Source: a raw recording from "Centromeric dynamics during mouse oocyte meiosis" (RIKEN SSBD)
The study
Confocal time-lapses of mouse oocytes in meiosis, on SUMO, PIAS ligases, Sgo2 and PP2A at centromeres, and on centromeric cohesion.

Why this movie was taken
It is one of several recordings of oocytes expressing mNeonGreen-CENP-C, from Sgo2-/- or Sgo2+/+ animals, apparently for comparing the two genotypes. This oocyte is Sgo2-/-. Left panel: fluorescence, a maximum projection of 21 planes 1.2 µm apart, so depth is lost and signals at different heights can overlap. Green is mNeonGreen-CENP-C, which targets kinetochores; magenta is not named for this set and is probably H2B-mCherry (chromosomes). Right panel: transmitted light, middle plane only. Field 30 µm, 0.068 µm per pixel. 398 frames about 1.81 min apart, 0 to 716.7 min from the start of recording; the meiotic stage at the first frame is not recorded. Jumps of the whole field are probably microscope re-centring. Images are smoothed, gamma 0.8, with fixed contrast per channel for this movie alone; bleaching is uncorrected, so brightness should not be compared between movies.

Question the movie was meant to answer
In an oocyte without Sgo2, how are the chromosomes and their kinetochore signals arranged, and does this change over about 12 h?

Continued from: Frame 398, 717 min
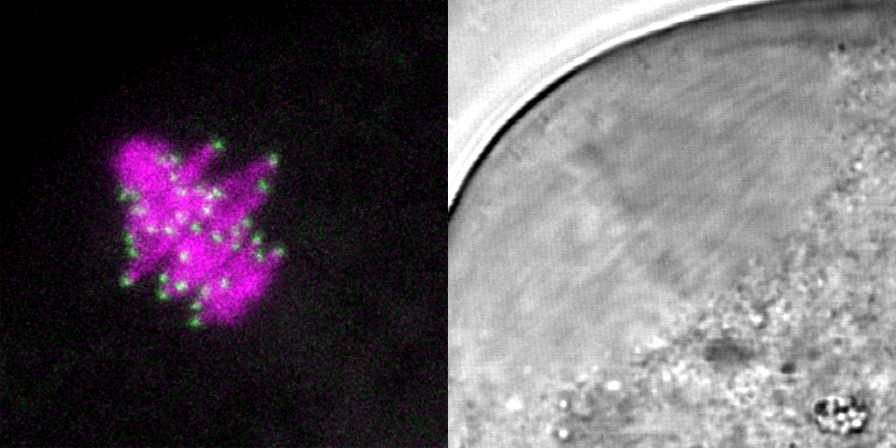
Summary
In meiosis I, kinetochore microtubules pull homologues toward opposite poles while crossovers and arm cohesin hold each bivalent together, until separase cuts the arm cohesin. This Sgo2-/- oocyte showed the pulling phase throughout. At 0 min most chromosomes already lay near the equator of a fibrous spindle, with one apart that shuttled beside the band and touched its end from about 87 min. Bivalents were repeatedly drawn into bars along the fibres, with CENP-C foci at pole-facing ends. The spindle turned by roughly 140° between about 60 and 211 min, partly perhaps through oocyte rolling but also relative to the cell edge, ending nearly parallel to it and then largely holding. Until about 316 min the mass was ragged, roughly 14 µm along the axis. It then tightened to 12 µm by 361 min and 10 µm by 462–552 min, a late congression into a lasting plate. Within that plate, single chromosomes were stretched toward one pole or the other and drawn back, including a recoil at 430–433 min. By 717 min the plate had loosened slightly and homologues had not parted, consistent with delay or arrest.

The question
The movie answers partly. Without Sgo2, chromosomes gather at the equator with CENP-C foci along both pole-facing edges and others projected within the mass, and the arrangement does change: a ragged band before about 316 min becomes a tight plate (361, 462, 552 min). Roughly forty foci throughout, with chromatin stretched between opposing kinetochores, favour bivalents in meiosis I. Close doublets never clearly separate, although projection hides pairing. Two other Sgo2-/- oocytes of the same session (L3, L4) also showed no anaphase over 12 h, whereas an Sgo2-/- oocyte from another session parted its homologues at about 444 min and later showed scattered, probably single, chromatids. One Sgo2+/+ oocyte divided at about 243 min; another had not by 437 min and showed similar thin CENP-C-led arms. So neither the arrest nor the stretched arms can be assigned to Sgo2 loss here, and centromeric protection is untested because no anaphase occurs.

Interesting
1. Stretched chromosomes recoil by about 3 µm within minutes (430–433 min). Bivalents probably act as elastic tethers that recoil when kinetochore microtubules lengthen or detach. I am fairly confident of the recoil, less so of its cause. In other work Sgo2 limits bivalent stretching through MCAK [PMC3816256]. Tracking both kinetochores of each bivalent in the original z-stacks of both genotypes, with labelled microtubules, would test it.

2. Neighbouring chromosomes sometimes shift together (652–661 min), while others move independently (670–686 min). Shared forces, perhaps from bridging fibres, may add to local kinetochore forces. Confidence is low because depth is lost. Correlating three-dimensional movements, then cutting single fibres with a laser, would separate these.

3. Even after congressing, the oocyte does not enter anaphase for some 5 h. Elsewhere, oocytes without Sgo2 silenced the checkpoint poorly: 61% extruded a polar body, about 2 h late, against 88% of wild type [PMC3816256]. But all three Sgo2-/- oocytes of this session that were compared stalled, so imaging stress or culture could equally block division. Imaging Mad2 and securin, inhibiting Mps1, and comparing imaged with unimaged Sgo2-/- and Sgo2+/- oocytes would test this. If inhibition triggers anaphase, sister cohesion could then be examined.

